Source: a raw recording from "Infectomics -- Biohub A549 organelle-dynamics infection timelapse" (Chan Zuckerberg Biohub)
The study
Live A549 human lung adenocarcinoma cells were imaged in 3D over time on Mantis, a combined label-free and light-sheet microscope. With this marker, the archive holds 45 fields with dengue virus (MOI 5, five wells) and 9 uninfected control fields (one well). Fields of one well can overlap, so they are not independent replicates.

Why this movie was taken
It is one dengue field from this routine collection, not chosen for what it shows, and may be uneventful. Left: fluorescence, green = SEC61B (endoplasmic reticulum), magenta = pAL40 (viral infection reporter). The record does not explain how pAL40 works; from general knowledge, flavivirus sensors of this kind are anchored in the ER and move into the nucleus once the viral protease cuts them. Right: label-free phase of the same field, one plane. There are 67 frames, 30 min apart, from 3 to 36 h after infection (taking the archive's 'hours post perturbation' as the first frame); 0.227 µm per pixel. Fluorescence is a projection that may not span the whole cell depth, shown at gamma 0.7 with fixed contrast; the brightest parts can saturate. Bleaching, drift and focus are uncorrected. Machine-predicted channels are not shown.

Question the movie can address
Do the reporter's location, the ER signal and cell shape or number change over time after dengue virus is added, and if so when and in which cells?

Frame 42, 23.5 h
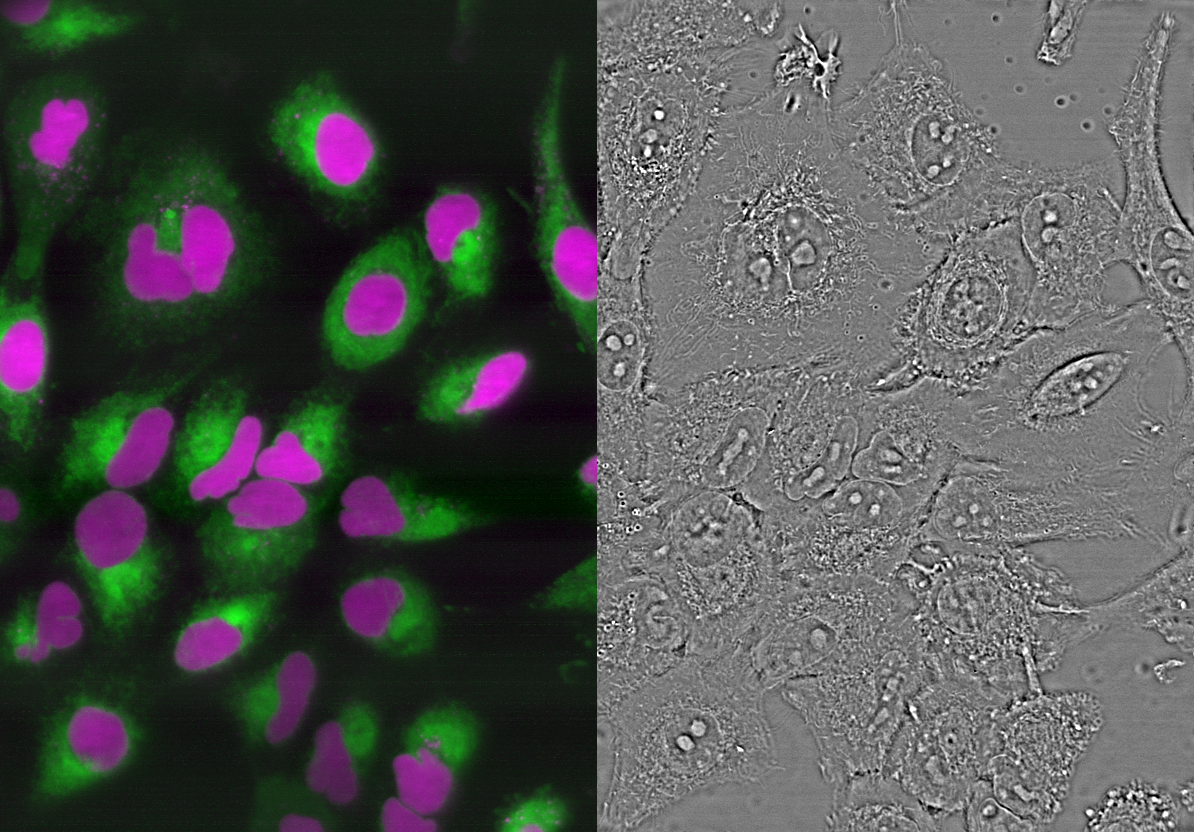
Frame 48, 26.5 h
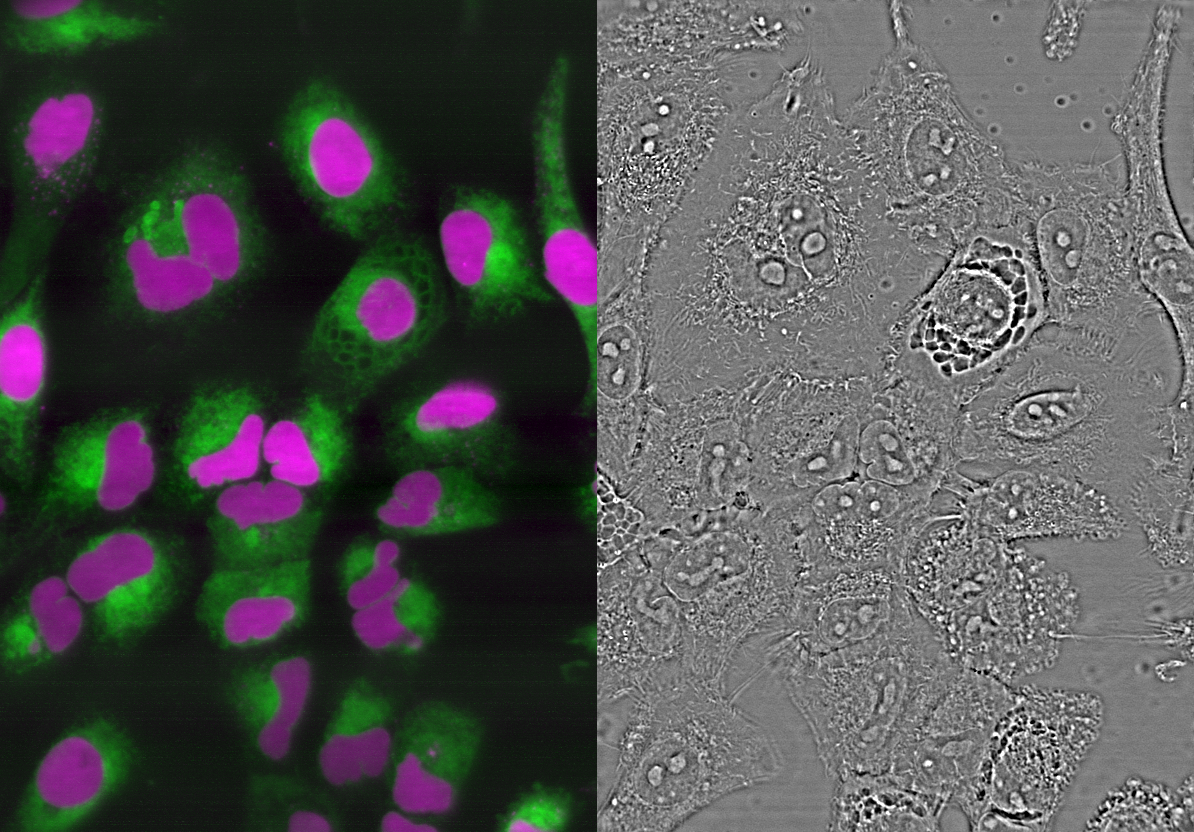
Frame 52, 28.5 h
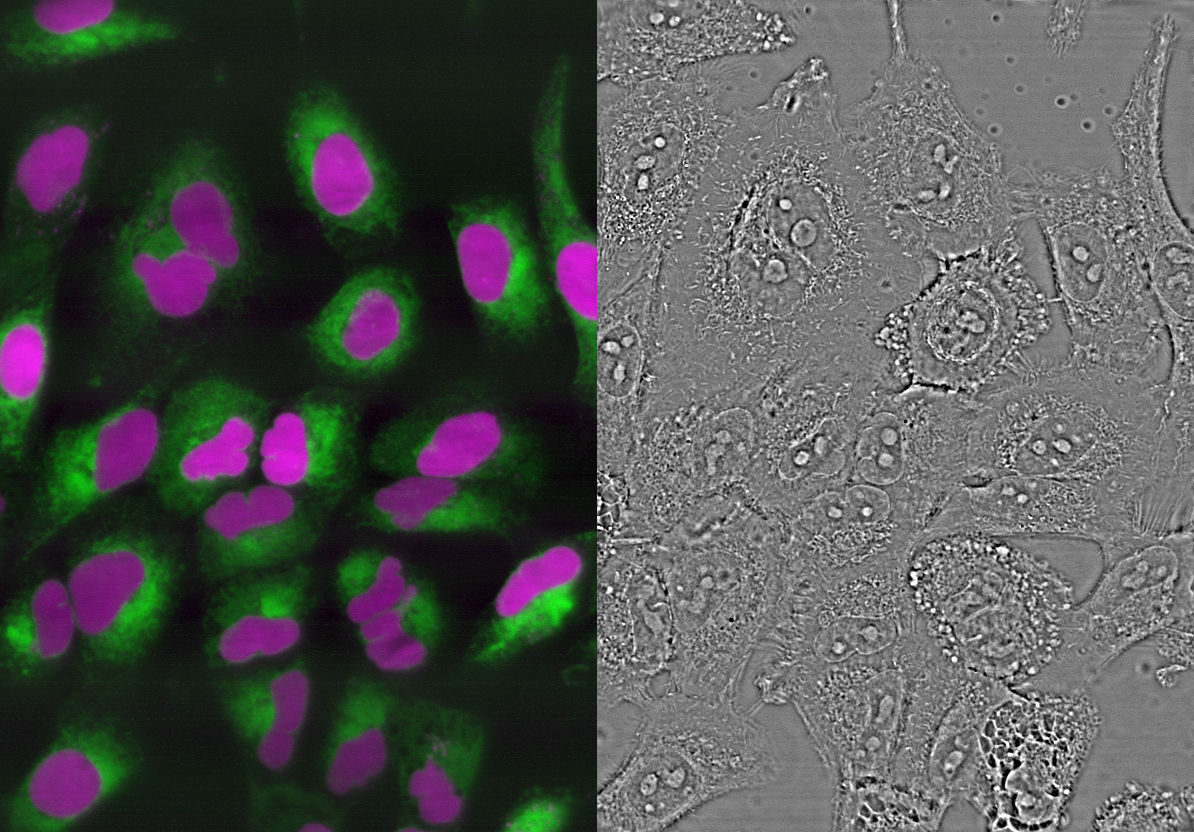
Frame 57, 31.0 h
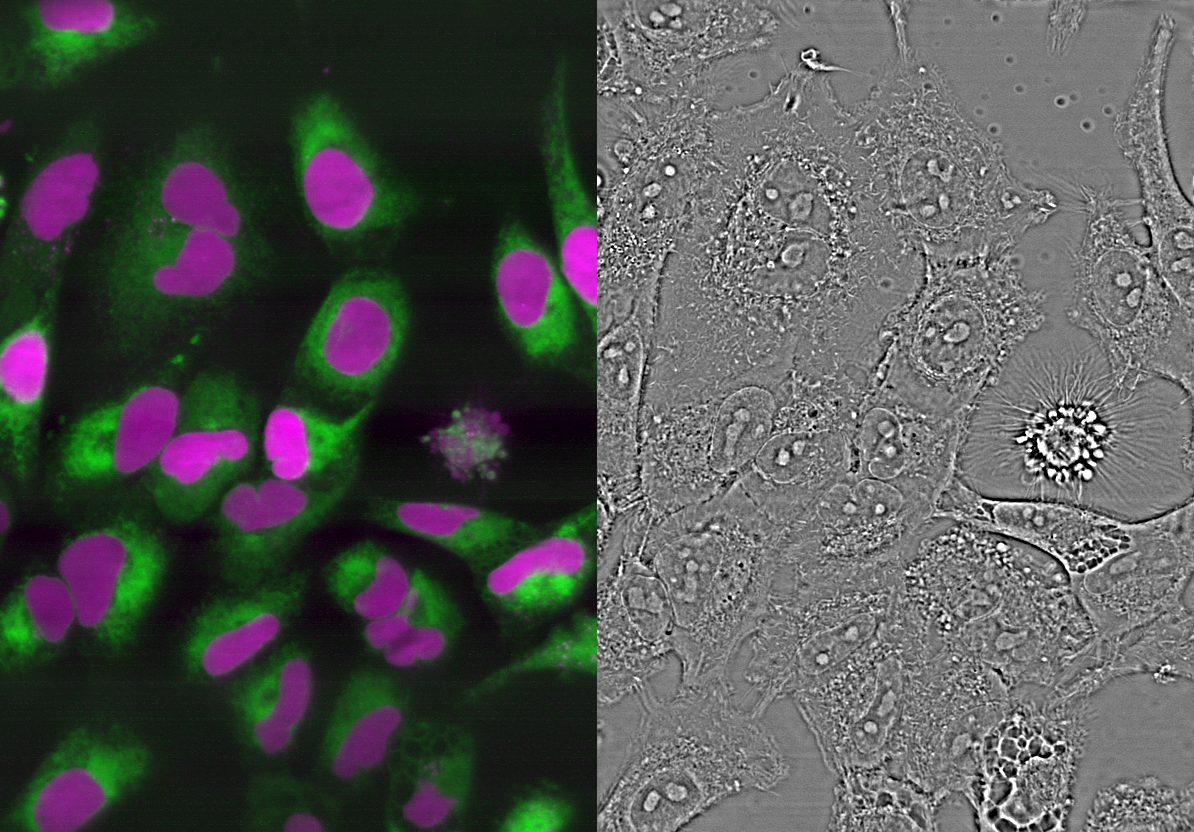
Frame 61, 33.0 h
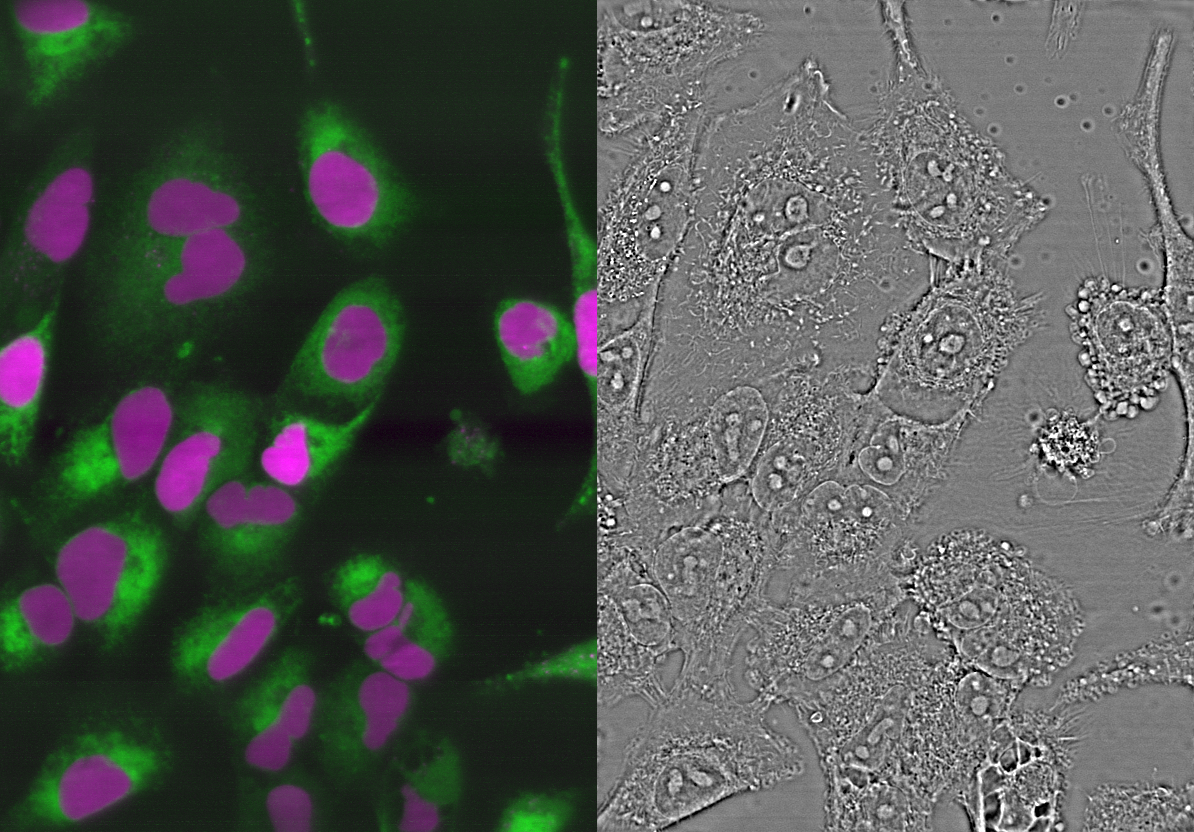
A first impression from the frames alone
Whole-cell vacuole honeycomb forms and clears within hours, with nuclear compaction and recovery. Frames: SEC61B gaps at 24.5 h become a cytoplasm-filling honeycomb at 26.5 h, still visible at 27.5 h and gone by 28.0 h. The nucleus shrinks, keeps pAL40, and later enlarges again as the cell respreads. The same cell had smaller reversible gaps at about 14-20 h, so it seems to pass through repeated episodes. Vacuolation in flavivirus infection is usually treated as a step toward death, but this cell lives on for at least 8 h. Inference: this may be a recoverable osmotic, endosomal or ER volume response. The nuclear shrinkage suggests that water or tension is shared between vacuoles and nucleus.

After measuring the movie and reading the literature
A dengue-infected cell clears its many vacuoles
Of eight dengue-infected human lung cells followed as their cytoplasm filled with bubble-like vacuoles, one lost them within about two hours and was intact eight hours later, one died, and six were still vacuolated when last viewed.

What is missing comes first. No 3D stack, compartment marker or blinded count of cell fates was available, and all controls come from one well. Cause and mechanism are therefore untested.

Large vacuoles late in flavivirus infection are usually read as a step toward death. The first reader pointed to one cell that seemed to come back. The pixels agree. At 25.5 h the cell is nearly smooth; at 26.0 h its cytoplasm is packed with dark, watery-looking vacuoles about 2 um across; at 27.5 h they are crumpled, and at 28.0 h they are gone. Vacuole area goes from 19 to 98 to 32 um2, with a background of 1-34. The vacuoles are holes in the SEC61B signal, and both channels lose them together while the rest of the field stays sharp. A change of plane is thus unlikely here, but the projection may not cover the full cell depth. The cell respreads and is intact at 36 h, though both fluorescent signals fade.

The nucleus shrinks from 175 to 118 um2 and later reaches 200; nine tracked neighbours shrank by at most about 5% over the same frames. The footprint does not contract at onset. But the nucleus stays small after clearance and was as small earlier without a honeycomb, so shared water or tension remains a guess. Integrated reporter signal also falls and returns, so part of the change may be how a rounder nucleus projects. The claim of repeated episodes reduces to isolated gaps.

All four dengue fields viewed gain vacuolated cells late; neither of two control fields shows a honeycomb. One control cell held a few large vacuoles that slowly vanished, so reversal as such is not peculiar to infection. Of eight honeycomb cells followed, one cleared, one died and six were still vacuolated when last viewed. Most therefore did not recover while watched. Four of four milder cells cleared, but follow-up was short, two were seen only in the phase plane, and one ends with clumped SEC61B. Cells were picked by eye, so these are not rates.

The record has no paper. A review already says that dengue makes vacuoles and that vacuolation can be transient; BK polyomavirus gives transient vacuoles; Zika vacuolation is described as ending in death. What is left as new is one late, whole-cell honeycomb that emptied in about 2 h. The key Zika paper could not be read. I rate this a new case of a known kind. The archived 3D stacks can test clearance; ER-lumen, LAMP1 or dextran labels would name the compartment.

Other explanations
1. Vacuoles only left the imaged plane (10% for the main cell; much more open for the phase-only cells in other3 and other4). Against, main cell: they vanish from the fluorescence projection in the same frames, through a crumpled stage, with the field still sharp. The projection may not span the cell, so 3D data are needed.
2. Infection-independent vacuolation of A549 cells (15%). For: 1 control cell (other6) had a few large SEC61B-poor vacuoles that waned from about 9.5 to 24 h, so reversal itself occurs without virus. Against: few, early and slow; no honeycomb in 2 of 2 control fields. One control well.
3. Early or interrupted vacuolating death (20%). For: a B4 cell went from honeycomb (30.5-33.5 h) to death at 34 h; the main cell's signals dim; one cleared B4 cell ends with clumped SEC61B. Against: the main cell respread, its nucleus enlarged and it was intact 8 h later.
4. Fluid or debris uptake, or bystander stress from dying neighbours. Untestable without tracers; surface blebs accompany clearance.
5. In other2 the largest dark area lies between two touching cells and may partly be a gap between cells.
6. Splice or repeated frame: rejected; the change is graded over frames 44-51 and local.

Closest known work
Nearest opened: PMC5342458, review; vacuolation can be transient or irreversible, dengue and West Nile viruses induce vacuoles presumably from ER by unknown mechanisms, and SV40 gives a transient first and irreversible second wave. Left as new: loss of a late, cytoplasm-filling honeycomb within about 2 h in one dengue-exposed, reporter-positive living cell.
PMC11581322 (opened): BK polyomavirus; transient Rab7/LAMP1 vacuoles with the ER marker excluded. Same: reversible, ER between vacuoles. Differs: different virus, massive uptake, population-level, about a day.
PMC6971992 (opened): review citing Monel 2017, time-lapse of ER-derived vacuoles ending in paraptosis-like death in Zika infection. Differs: end point death.
PMC5470047 (Monel 2017; tried, not in the open collection): closest primary paper; a report of recovery there is not excluded.
PMC7508361 and PMC9555206 (opened): Zika vacuolation in myoblasts and neural progenitors, treated as paraptosis-like; no reversal in the passages read.
PMC8121593 (opened): dengue raises vacuolated monocytes in blood (82.5% vs 24%); fixed smears, no single-cell fate.
PMC4823927 (not opened, listed): dengue ER stress and autophagy protect cells from death.

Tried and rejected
Whole-field count of round phase-dark objects: trend only, because it also counts mitotic and dead-cell edges. General nucleus-vacuole coupling: correlation -0.15. SEC61B texture as a vacuole measure: not specific late in the movie. Repeated episodes at 14-20 h: only isolated small gaps. Controls searched for honeycombs at 8 full-field phase time points each: none, while the same view finds them in the dengue fields. Footprint depends on threshold, but its rise-fall-rise held at three. A guessed paper id was unrelated and is ignored. Not done: 3D volumes, 2 of the 4 listed control movies and 1 of the 4 other listed dengue movies, blinded fate census.

